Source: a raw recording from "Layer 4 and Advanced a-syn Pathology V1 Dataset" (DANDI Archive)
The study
Alpha-synuclein preformed fibrils, which seed Lewy-like aggregates, were injected into mouse primary visual cortex (V1), and neuronal calcium was imaged there in vivo, in layer 4 at 3-6 months and in another mouse line at an advanced stage of pathology.

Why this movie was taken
It is one of many recordings collected to follow activity after injection, and was not chosen for what it shows. It is a spontaneous activity run in a live Scnn1a-Cre:GCaMP8s mouse, 4 months after injection; the file does not say whether the mouse got fibrils or was a control. Two-photon imaging of GCaMP8s, mainly in layer 4 excitatory neurons; it brightens when they fire and does not label aggregates. Left: fluorescence, fixed contrast. Right: same field, dF/F above each pixel's 30th percentile in this clip, 0% (black) to +88% (white); decreases are not shown, fine speckle is noise and embossed edges are tissue motion. Excerpt of 59.6 s from the middle of a longer run; 10 Hz raw frames averaged in fours (0.4 s per frame), so fast events are blurred. Rigidly aligned, smoothed, no bleaching correction. Spatial scale not recorded; the picture may be rotated or mirrored.

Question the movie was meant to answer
What spontaneous calcium activity, if any, do the labelled V1 neurons show, and how is it distributed across cells and time?

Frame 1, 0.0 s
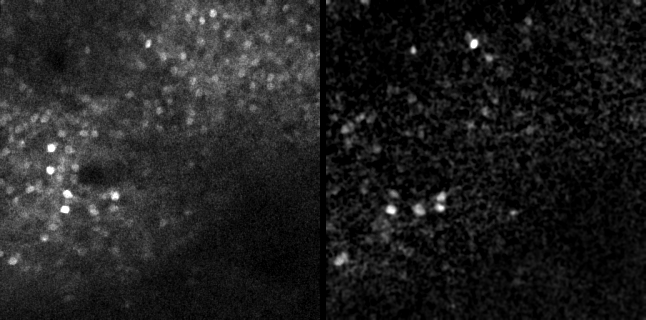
These are excitatory neurons of mouse V1, mostly layer 4 cells, which normally receive visual input from the thalamus, excite one another and pass activity on to other layers. When one fires, calcium enters through voltage-gated channels and GCaMP8s brightens; as calcium is pumped out, the signal falls. Without a stimulus, spikes arise from recurrent and thalamic input and from brain state. In other work, seeded alpha-synuclein can disturb synapses and excitability, but this animal's treatment is unknown and aggregates are unlabelled, so the run can show only how activity is shared among cells and over time.

The labelled somata lie in two patches separated by dim tissue, perhaps because the plane cuts the layer unevenly or expression is patchy; the small dark gaps are probably blood vessels. Activity is already sparse and uneven. A handful of cells beside the lower dark gap, and one at the edge of the other patch, stand well above their own quiet level, while most neighbours do not. Of the two brightest somata stacked in the first patch, the lower shows almost no dF/F and the upper only about a quarter above its baseline, so their brightness is mostly baseline: strong expression or steadily high calcium, rather than a new burst. One frame cannot tell whether the active cells fire together.

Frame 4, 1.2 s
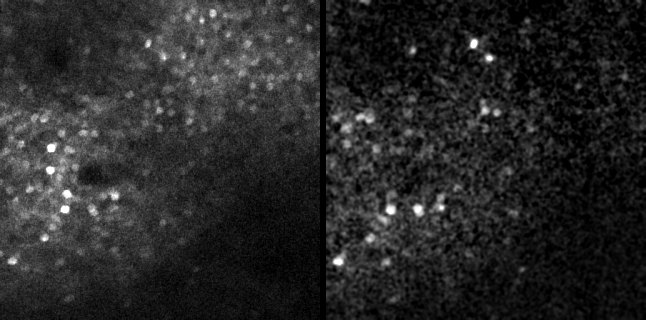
More neurons join in, but at different times, so this looks like staggered recruitment rather than a synchronous network burst. Beside the lower gap, the middle cell climbs to a strong signal by 0.8 s, while the pair next to it, already active at the start, fades, its upper member most. The cell at the outer edge of the same patch rises by 0.4 s and stays high. In the other patch, the active edge cell holds its signal and a close neighbour, moderately active at the start, strengthens by 0.8 s, as does a weaker pair deeper in. GCaMP8s decays within a fraction of a second after brief activity (half-decay about 0.2 s in fly visual neurons, PMC10060165), so cells bright throughout are probably still firing repeatedly.

By 1.2 s a few clustered somata in the first patch rise modestly, with a diffuse increase around them. Shared input or neuropil activity could explain this, but so could slight tissue motion. The upper of the two brightest somata also rises, to about 40% above its baseline, while the lower stays nearly flat.

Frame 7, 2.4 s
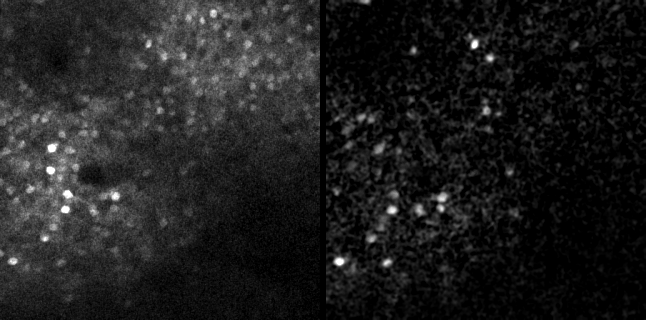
Firing is passing between neighbouring neurons while a few cells keep going, so activity is turning over cell by cell instead of ending as one network event. Beside the lower gap, the middle cell, strongest at about 1.2 s, declines by 2.0 s as calcium is cleared faster than new spikes bring it in. The upper member of the adjacent pair, which had faded earlier, climbs again and is bright by 2.4 s, so it has probably fired a fresh burst. Lower in the patch, a previously weak cell jumps by 2.0 s and holds. The outer-edge cell and the edge cell of the other patch stay high throughout, consistent with sustained firing, while one member of the deeper pair fades.

The modest clustered rise and its diffuse surround also subside by 2.4 s. Waning local input would fit, but the background also drops elsewhere in the field, so a small focus or motion change could contribute.

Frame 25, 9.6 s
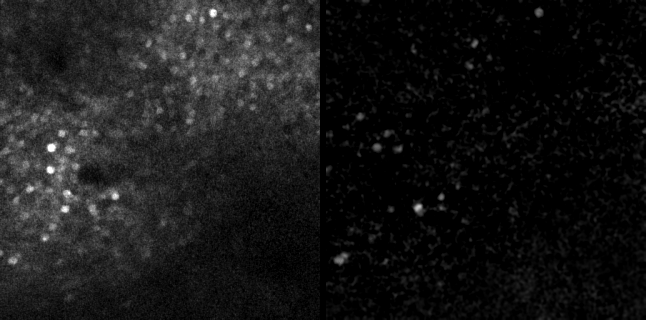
Activity in the layer 4 network keeps changing hands, then falls sharply across many cells at once. The soma at the base of the first patch's bright cluster, one of the strongest at the start, has already lost half its signal by 4.8 s. The middle cell beside the lower gap stays moderately active, then fires a strong fresh burst by 7.2 s that lasts past 8.0 s. Its neighbours rise only modestly, which argues against a synchronous local burst, though one deep cell in the other patch also surges briefly at 6.4 s. The edge cell of the other patch is high to 5.6 s and then declines steadily, while the outer-edge cell lasts until 8.0 s.

Between 8.0 and 8.8 s most of the remaining active cells weaken together, and by 9.6 s the middle cell has lost nearly half its peak, as calcium clearance outpaces new entry. The diffuse signal, which had risen and fallen every second or two, drops in the same step by about 15% of baseline in the first patch. A withdrawal of common input or a change in brain state would fit. The dim tissue and the vessel gap darken too, though the dim tissue less, so neuropil cannot be separated from an optical change here.

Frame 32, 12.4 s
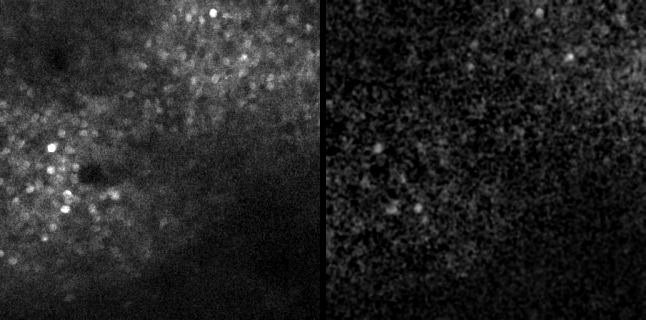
Layer 4 stays quiet for about 2.4 s, then a brief diffuse rise spans the whole field. The outer-edge cell finishes its decline by 10.4 s and several weak neighbours fade with it, as expected when calcium is cleared without new spikes. The upper bright soma and the middle cell beside the lower gap keep a modest signal, probably from continued firing. One cell low in the first patch rises briefly at 11.2 s and is weaker by 11.6 s, a probable isolated short burst. The lower bright soma dims by 11.6 s against steady surroundings, so its baseline is not entirely fixed: its calcium is falling, or it is leaving the plane.

At 12.4 s the diffuse signal rises by roughly 10 to 15% in both patches within one frame. Common input or a change in brain state, seen in neuropil, would fit, but the dimmest tissue and the vessel gap brighten with it, so a field-wide optical change could contribute. One cell in the other patch brightens sharply and the soma at the base of the first patch's bright cluster more modestly, but most somata do not stand out.

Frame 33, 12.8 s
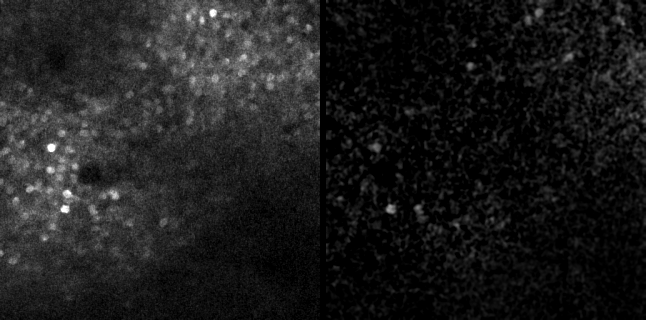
The diffuse rise lasts no more than one or two frames, so it is weak evidence for a shared network event. By 12.8 s the layer 4 signal is back near its quiet level over most of the field, with a remnant toward the far edge of the other patch. GCaMP8s can fall this fast after a brief volley, so a short common input remains possible. Many somata look crisper as the background drops, but the fine structure of the tissue does not go back to what it was before the rise, so a simple loss and return of focus does not explain the event. A small lasting shift of the plane may have come with it.

Individual neurons still differ from one another. The cell that brightened sharply in the other patch is already fading, consistent with a short burst, and the upper bright soma and the middle cell beside the gap weaken. The soma at the base of the first patch's cluster stands out more clearly, while a small cell between the patches holds its signal, so these two may still be firing. Activity is again sparse and cell-specific.

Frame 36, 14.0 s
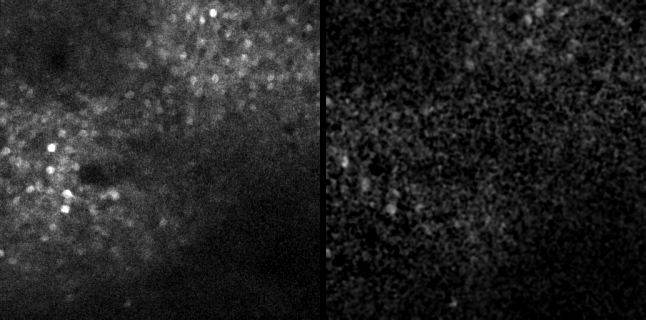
A few layer 4 neurons stay active through a quiet period, then a second diffuse rise spans both patches. By 13.2 s the first patch's neuropil is near its lowest, yet the soma at the base of its bright cluster keeps a signal through 14.0 s, so it is probably still firing. The small cell between the patches also holds. The middle cell beside the lower gap weakens by 13.2 s and the upper bright soma loses most of its rise by 13.6 s, consistent with calcium clearance outpacing entry.

Some cells near the outer edge of the other patch strengthen at 13.6 s, when one outer cell of the first patch also begins to rise, just before the diffuse signal climbs at 14.0 s. That outer cell then brightens sharply, with weaker rises in a neighbour and in the upper soma at the cluster's base. A volley of shared input could produce this, as could the brief rise at 12.4 s. However, the dim tissue and vessel gap brighten too, and the fine structure keeps drifting away from the earlier view, so a shift of the plane may help reveal some of these cells.

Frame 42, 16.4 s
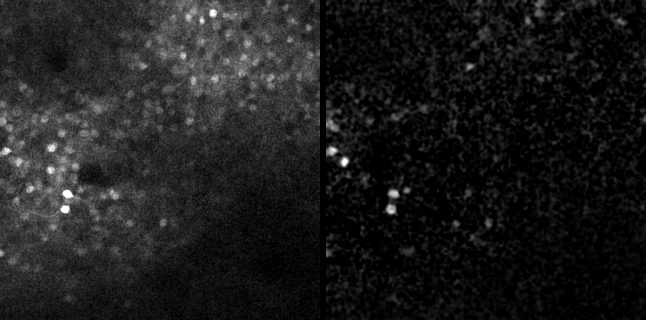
Activity in layer 4 contracts from a diffuse rise to a few persistently active neurons, mainly two neighbouring pairs in the first patch. The diffuse signal largely subsides by 14.8 s, returns weakly around 15.6 s and is low again at 16.4 s, while both pairs strengthen. At the base of the cluster, the upper cell climbs by 14.8 s and its partner catches up by about 16.0 s. At the outer edge, both cells are active by 14.4 s and the inner one surges by 15.6 s. Holding such signals for about a second or more probably requires repeated spiking. Shared local input or coupling could link partners, but their differing time courses argue against one synchronous burst.

In the other patch, a small group is active from 14.4 to 15.2 s, then fades as calcium is cleared. A thin process beside the basal pair becomes visible by 16.4 s, while a bright soma higher in the cluster dims. A small focus shift could contribute to both, and to part of the pairs' rise.

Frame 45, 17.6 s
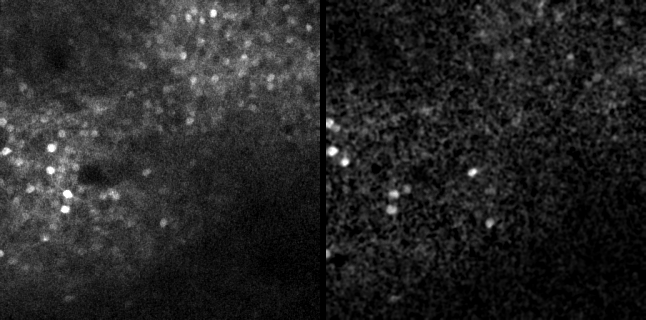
The layer 4 network adds new active cells while the earlier pairs keep going, so activity spreads cell by cell instead of moving as one burst. In the sparse tissue beyond the lower gap, a previously quiet neuron is barely detectable at 16.8 s, clear at 17.2 s and strong by 17.6 s. GCaMP8s responds to a spike within a fraction of a second, so this climb probably reflects accumulating spikes. A more distant cell strengthens more gradually, and separate cells at the outer edge of the first patch also rise.

Both members of the outer-edge pair stay strong, and the basal pair remains active after a small dip in its lower member, probably still firing.

The thin process beside the basal pair fades as two bright somata higher in the cluster recover with little dF/F. This favours the plane returning over new firing there. The pairs' persistence through that return argues against focus as their main cause, although the new cells appear in the same frames. A diffuse rise of about 10% spans both patches by 17.6 s, as large as the one at 14.0 s, and again the dim tissue brightens with it, so it is not a clear network event.

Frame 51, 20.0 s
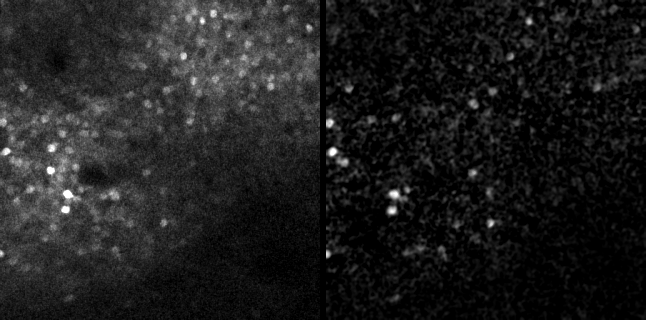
The main players in layer 4 hold on while their firing waxes and wanes separately. In the basal pair, the upper cell strengthens by 18.4 s, but its partner surges only at 18.8 to 19.2 s and eases by 20.0 s, when the upper cell is strong again. This staggering fits separate bursts on top of shared excitatory drive better than one common burst. The outer-edge pair diverges too: the outer cell dips around 18.4 s and recovers, whereas the inner one declines.

The newly recruited neuron beyond the lower gap loses about a third of its peak by 18.4 s, then levels off, at about 40% above its baseline at 20.0 s. Calcium clearance alone should have continued that fall, so it probably still fires at a lower rate. The more distant cell persists.

From about 19.2 s, scattered weak cells emerge between the patches and in the other patch. Late recruitment is possible, but the upper bright soma dims by 20.0 s, so a focus shift probably contributes.

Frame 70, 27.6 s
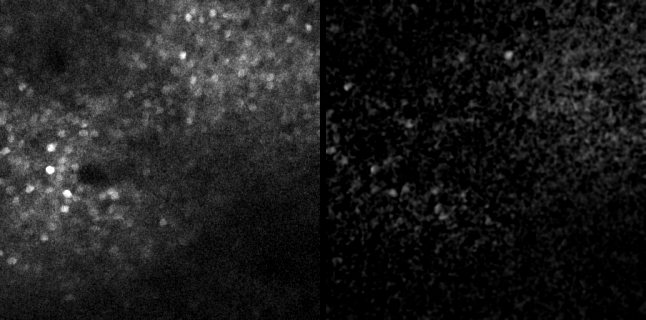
The sustained layer 4 neurons first brighten again and then wind down, partly each in its own time and partly in one shared step, leaving the first patch weakly active by 27.6 s. In the basal pair, the lower cell weakens from 22.8 s, while the upper stays strong to 24.8 s. At the outer edge, the inner cell peaks near 22.0 s as its partner eases. The neuron beyond the lower gap brightens again from 20.4 s, which supports continued firing, and keeps a signal to 26.4 s. These differences suggest tapering, cell-specific drive.

At 25.2 s, however, several of these cells drop within one frame as the diffuse signal collapses in both patches. A loss of common input would fit, but the dim tissue and vessel gap also end lower, so an optical change may add to it. A cell at the near edge of the other patch, strong from 21.6 s, barely loses signal at that step and stays bright to 27.2 s, so it is probably still firing on its own.

At 27.6 s a new diffuse rise appears mostly in the other patch with few somata standing out. Regional neuropil input is possible, as is a tilt or focus shift, since some somata there also change.

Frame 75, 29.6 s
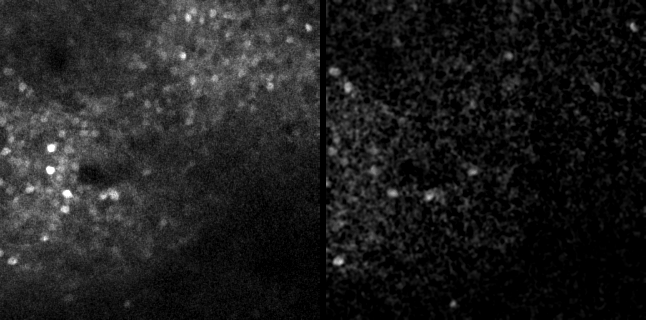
The layer 4 network drops to a state nearly as quiet as the spell around 10 to 12 s, then several widely spaced neurons become active within about 0.4 s of each other, closer in time than most earlier recruitment. The diffuse rise in the other patch mostly collapses by 28.0 s, and by 28.4 s only a few somata stand out. One cell at the edge of the first patch, raised at 27.6 s, peaks at 28.0 s and is weaker by 28.4 s, a probable short burst.

At 28.8 s cells rise along the outer edge of the first patch, low in it, at the cluster's base, beyond the lower gap and, more weakly, farther out in the sparse tissue and at the far edge of the other patch. A cell beside the gap joins by 29.6 s. Common excitatory input could bring these cells in together, although most somata stay quiet.

The upper bright soma brightens sharply in the same frame, and the diffuse signal climbs by about 16% of baseline in the first patch by 29.6 s but by less than half that in the other. A tilt or focus shift could therefore exaggerate the apparent synchrony, although regional input would also fit.

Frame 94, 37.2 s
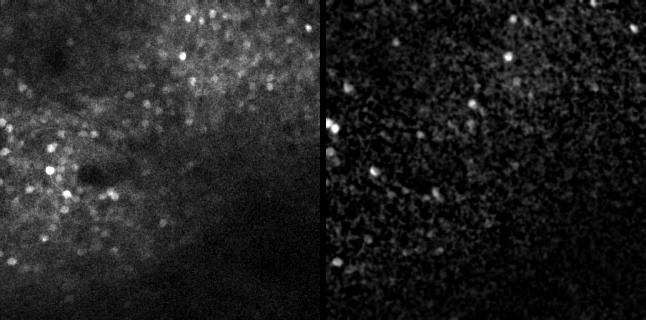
The near-synchronous group breaks up, and layer 4 returns to cell-by-cell activity with a longer, stronger episode in two adjacent neurons. By 30.8 s the diffuse signal has collapsed and most of that group is weaker. The neuron beyond the lower gap is brighter again at 32.0 to 33.6 s, while a cell low in the first patch is weak at 32.0 s and strong at 33.6 to 36.0 s. Such divergence suggests that any common input was brief and each cell's own drive then set its firing.

The adjacent pair, at the outer edge of the first patch, is active by 33.6 s and very bright by 36.0 to 37.2 s. Calcium would clear within that time without new spikes, so both probably fire repeatedly, perhaps through shared input. A cell above the lower gap peaks around 34.8 to 36.0 s, then fades.

At 37.2 s one cell in the other patch and one between the patches stand out. The lower bright soma also gains a lopsided signal as the upper one dims sharply, so motion or a focus shift probably contributes there.

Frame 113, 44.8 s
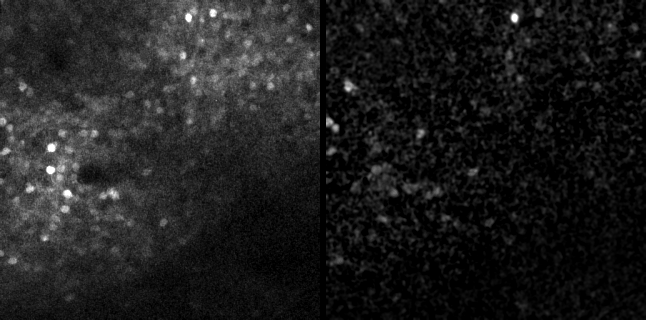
The layer 4 network shifts its strongest activity toward one neuron in the other patch, while several first-patch cells keep going for seconds and then taper. That neuron is moderately active at 37.2 s, climbs by 38.8 s and stays very bright to 44.8 s. A cell a few soma widths away, bright at first, fades from 40.8 s to a brief low at 43.6 s and then holds a weak signal. The far-edge cell also falls by 40.8 s but flickers back at 42.8 s. Seconds of signal probably require repeated spiking, and these opposite courses argue for cell-specific drive rather than a shared burst.

The adjacent pair at the outer edge of the first patch stays strong to about 42 s, then tapers unevenly; both members are weaker by 44.8 s. Their fast fluctuations do not track each other, so a common input could at most set the slow envelope. A lower cell near that edge dips at 38.4 s, surges by 39.6 s and declines from 43.2 s.

Several weaker cells low in the first patch appear around 39.2 to 39.6 s just as the upper bright soma recovers, so a focus shift may contribute to their apparent recruitment.

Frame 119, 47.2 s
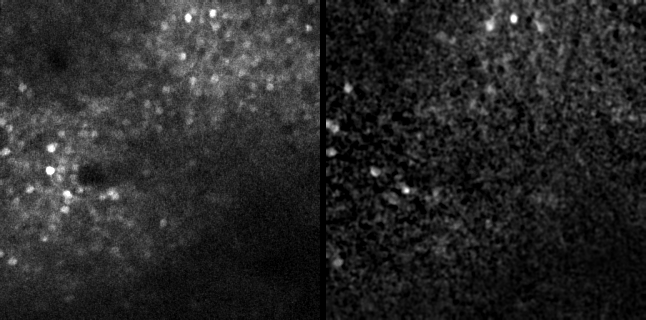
The layer 4 network keeps one neuron in the other patch highly active while earlier participants fluctuate on their own schedules. That neuron stays very bright throughout, probably from continued repetitive firing. An adjacent soma near the outer edge of that patch strengthens modestly from 45.6 to 46.8 s, and the nearby cell that had faded stays weak until it rises at 46.8 s. At the outer edge of the first patch, the adjacent pair is up at 45.6 s, but one member sags again by 46.0 s while the other holds. The brief recovery therefore gives little support for a common input. The lower cell near that edge rises again, while a cell farther up fades.

After a quiet spell at 46.0 to 46.4 s, a diffuse rise begins at 46.8 s and is strongest in the other patch by 47.2 s, when two somata flanking the persistent neuron stand out. Neuropil input could contribute. However, the dim tissue brightens almost as much, the upper bright soma dims, the lower one gains a lopsided signal, and a small soma beside the cluster's base emerges. A shift of the plane probably accounts for much of this.

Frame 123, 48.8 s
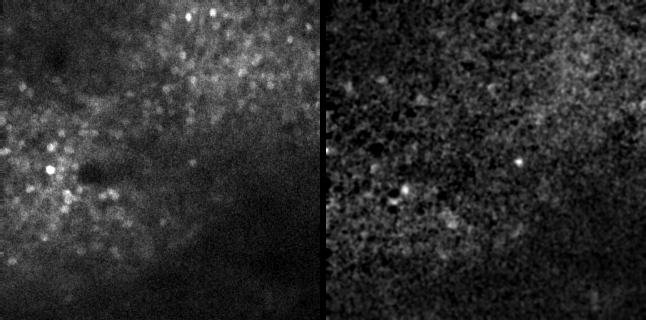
The set of active layer 4 neurons turns over, but the imaging plane is moving at the same time, so much of the exchange may not be firing. A previously quiet cell in the sparse tissue between the patches is at most faint at 47.2 s, clear by 47.6 s and bright through 48.8 s while the tissue around it stays dark. A burst followed by continued spiking would explain this, but so would the cell entering the plane.

The persistent neuron in the other patch weakens from 47.6 s to less than half its signal by 48.8 s, and its two flanking somata fade as well. The outer-edge pair of the first patch, the lower cell near that edge and one farther up all lose signal over the same second or so. Tapering firing could do this in one cell; a parallel loss in so many fits a shift of the plane better. The upper basal cell falls to its quiet level while a small soma beside it stays bright and another emerges, so neighbours are probably replacing it in the plane.

At 48.8 s a diffuse rise spans the field, including the dim tissue and the vessel gap, and the upper bright soma dims. Neuropil input remains possible but cannot be isolated.

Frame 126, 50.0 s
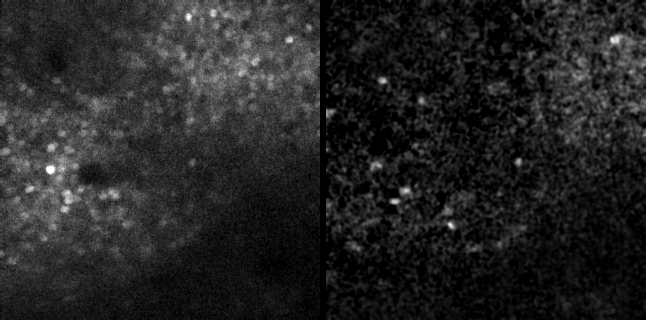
The apparent recruitment of widely separated layer 4 neurons coincides with the largest change of plane so far, so firing and displacement cannot be told apart. One cell low in the first patch is bright by 48.8 s, one at the upper edge of that patch peaks at 49.2 s, and a neuron deep in the other patch becomes strong by 49.6 s. Over the same second the upper bright soma sinks further into its surroundings, about a tenth of all somata fall far below their usual contrast, and dark soma-shaped holes open across the first patch. In other awake mice the brain shifts along the optical axis by several micrometres (PMC7318612), and a larger shift would swap one set of cells for another like this.

The cell between the patches loses signal gradually, through waning firing or drift. At the cluster base, the two bright cells are not the earlier basal pair but neighbours revealed beside them.

The diffuse rise lasts through 49.6 s, then largely collapses in the first patch but lingers in the other. The new cells outlast that drop, so neuropil spill-over is not their main source. The dim tissue and vessel gap rose as much as the patches, which weakens a neuropil reading.

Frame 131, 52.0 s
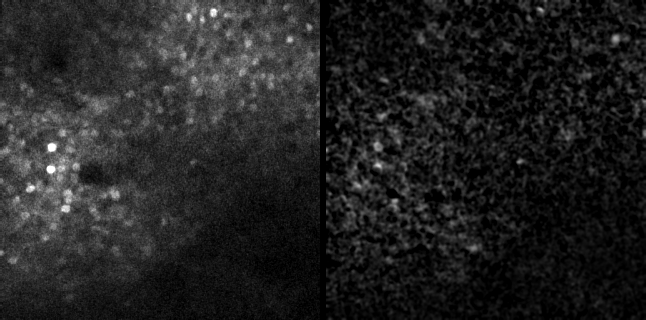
Layer 4 seems to lose most of its active neurons by 52.0 s, but this is probably in large part the imaging plane moving back rather than firing ending. The upper bright soma stays dim through 50.8 s, begins to recover at 51.2 s and is bright again by 51.6 to 52.0 s, while the dark soma-shaped holes close. Over the same interval the cell at the upper edge of the first patch, the cell low in it, the small soma at the cluster's base and the deep neuron of the other patch all lose signal. Since these cells had appeared as that soma dimmed, the recruitment was probably partly cells carried into the plane and out again.

The decline is gradual in each cell, so waning firing cannot be excluded. A neuron near the deep cell brightens further at 50.4 to 51.2 s and then fades, a possible short burst, although a dark spot beside it suggests displacement. A diffuse rise returns from 51.6 s, mainly in the first patch by 52.0 s, without a group of somata standing out, and the vessel gap brightens with it, so it is weak evidence for shared activity.

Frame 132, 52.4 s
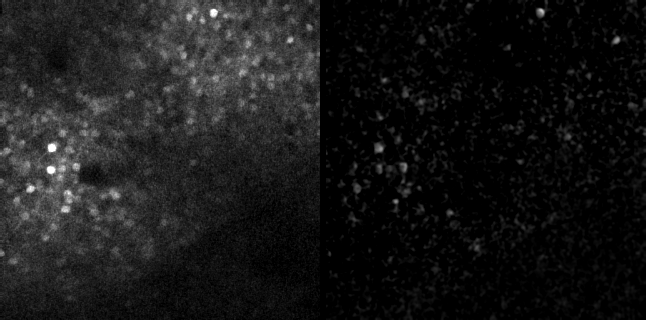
The diffuse rise in layer 4 collapses within 0.4 s, leaving a few neurons standing out on their own. The signal drops to near its quiet level in both patches while somata stay visible and look slightly crisper. A brief volley of input ending could do this, since GCaMP8s clears quickly, but the drop also reaches the sparse tissue and the vessel gap, so an optical change probably contributes.

Against this drop, a neuron at the outer edge of the other patch, only weakly raised at 52.0 s, brightens clearly. Its rise while its surroundings dim rules out neuropil spill-over. Fresh spiking is possible, but the upper bright soma gains contrast in the same step, so both may still be coming back into the plane. The deep neuron of that patch keeps most of its signal, probably through continued firing. In the first patch, a cell beside the lower gap gains a modest signal, and the upper bright soma keeps some dF/F. The lower bright soma's lopsided signal largely evens out, which points to displacement rather than a burst at 52.0 s. The faint cell between the patches weakens.

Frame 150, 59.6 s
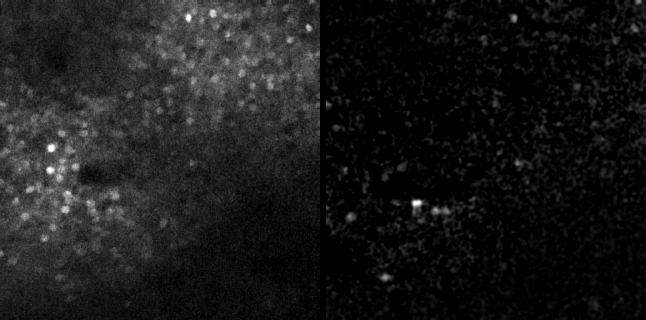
Layer 4 ends the clip with activity passing between individual neurons rather than gathering into a burst, and with an earlier leader returning. In the other patch, the outer-edge neuron that had just brightened peaks around 53.6 s and declines to about half by 55.2 s. The long-running neuron next to it, which had faded around 48 to 50 s, climbs again from 54.4 s and stays active to the end, strongest at 56.4 and 58.0 s, probably by repeated firing. Its return means that its loss was temporary or partly due to the plane. In the first patch, the upper bright soma peaks at 54.8 s and tapers to near baseline by 59.6 s. A cell low in that patch is active from about 54.4 to 56.8 s, one below the lower gap peaks at 56.0 s, and another farther down is active from 58.0 s. The cell between the patches returns at 58.0 s.

A small diffuse rise at 56.0 s is gone by 57.2 s, too weak to show shared input. At 59.6 s three cells below the gap are prominent, but at least two were already active earlier, so they are not a new synchronous event. The strongest has a straight-cut edge beside a dark band, so displacement may exaggerate it.

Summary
Layer 4 excitatory neurons in V1 normally combine thalamic input with excitation from one another. When a cell spikes, calcium enters and GCaMP8s brightens, then dims as calcium is cleared. In this run, activity stayed sparse and its members changed over time. At 0 s a handful of neurons were active, and they were joined and replaced at different times until most weakened together between 8.0 and 8.8 s, giving a quiet spell to about 12 s. From 14.4 s, two neighbouring pairs in the first patch became active and persisted, with waxing and waning; several cells then dropped together at 25.2 s. Several distant neurons rose within about 0.4 s at 28.8 s, then diverged. From 33.6 s an adjacent pair was active for about ten seconds, and one neuron in the other patch stayed bright from 38.8 to 47.2 s. Between 47.2 and 51.6 s the imaging plane shifted: bright somata dimmed, dark soma-shaped holes opened and other somata appeared, so the turnover then is not safely firing. Afterwards single cells again took turns, and the long-running neuron returned. Signals this long probably require repeated spiking. Diffuse rises recurred, and most also lit the dim tissue and a vessel.

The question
The movie answers the question partly. The labelled neurons show clear spontaneous activity: individual somata rise well above their own quiet level while most stay near it. Activity is spread over both patches and the sparse tissue between and beyond them, with brief bursts lasting about a second and episodes lasting several seconds, as in two other runs from this mouse and one from another. The frames at 0, 17.6, 37.2 and 44.8 s show this best, and 11.6 s shows a quiet state. No convincing burst of the whole network appears. Whether the shared falls at 8.8 and 25.2 s, the diffuse rises such as 14.0 and 27.6 s, or the near-synchrony at 28.8 s are shared activity remains unsettled, because an optical change or focus shift could contribute. Cells that appear only around 48 to 51 s should not be counted as recruited. Without a known treatment, nothing here can be attributed to alpha-synuclein.

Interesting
First, one neuron in the other patch stays very bright for about eight seconds while a cell a few soma widths away fades (38.8 to 47.2 s), and it is active again from 54.4 s. This could reflect cell-specific drive, raised excitability or slow calcium clearance. I am fairly confident of the persistence, but not of its cause, and its fall in between coincides with the plane shift. Targeted electrical recording, and comparison with known fibril and control mice, would test it.

Second, adjacent neurons share slow episodes but not their faster ups and downs. In the outer-edge pair active from 33.6 s, fluctuations over a few seconds are uncorrelated, and in the basal pair they are staggered around 18 to 20 s. Separate drive on a shared slow input would fit, but slow movement could also shape both envelopes, so confidence is low. Correlation against distance, over longer runs with axial motion tracked, would help.

Third, the lower of two very bright somata shows almost no dF/F at 0 s, and the upper only a modest rise. Strong expression or steadily high calcium could explain this, and the baseline calculation cannot separate them. Confidence in the cause is low. A calcium-independent marker or lifetime imaging would decide.

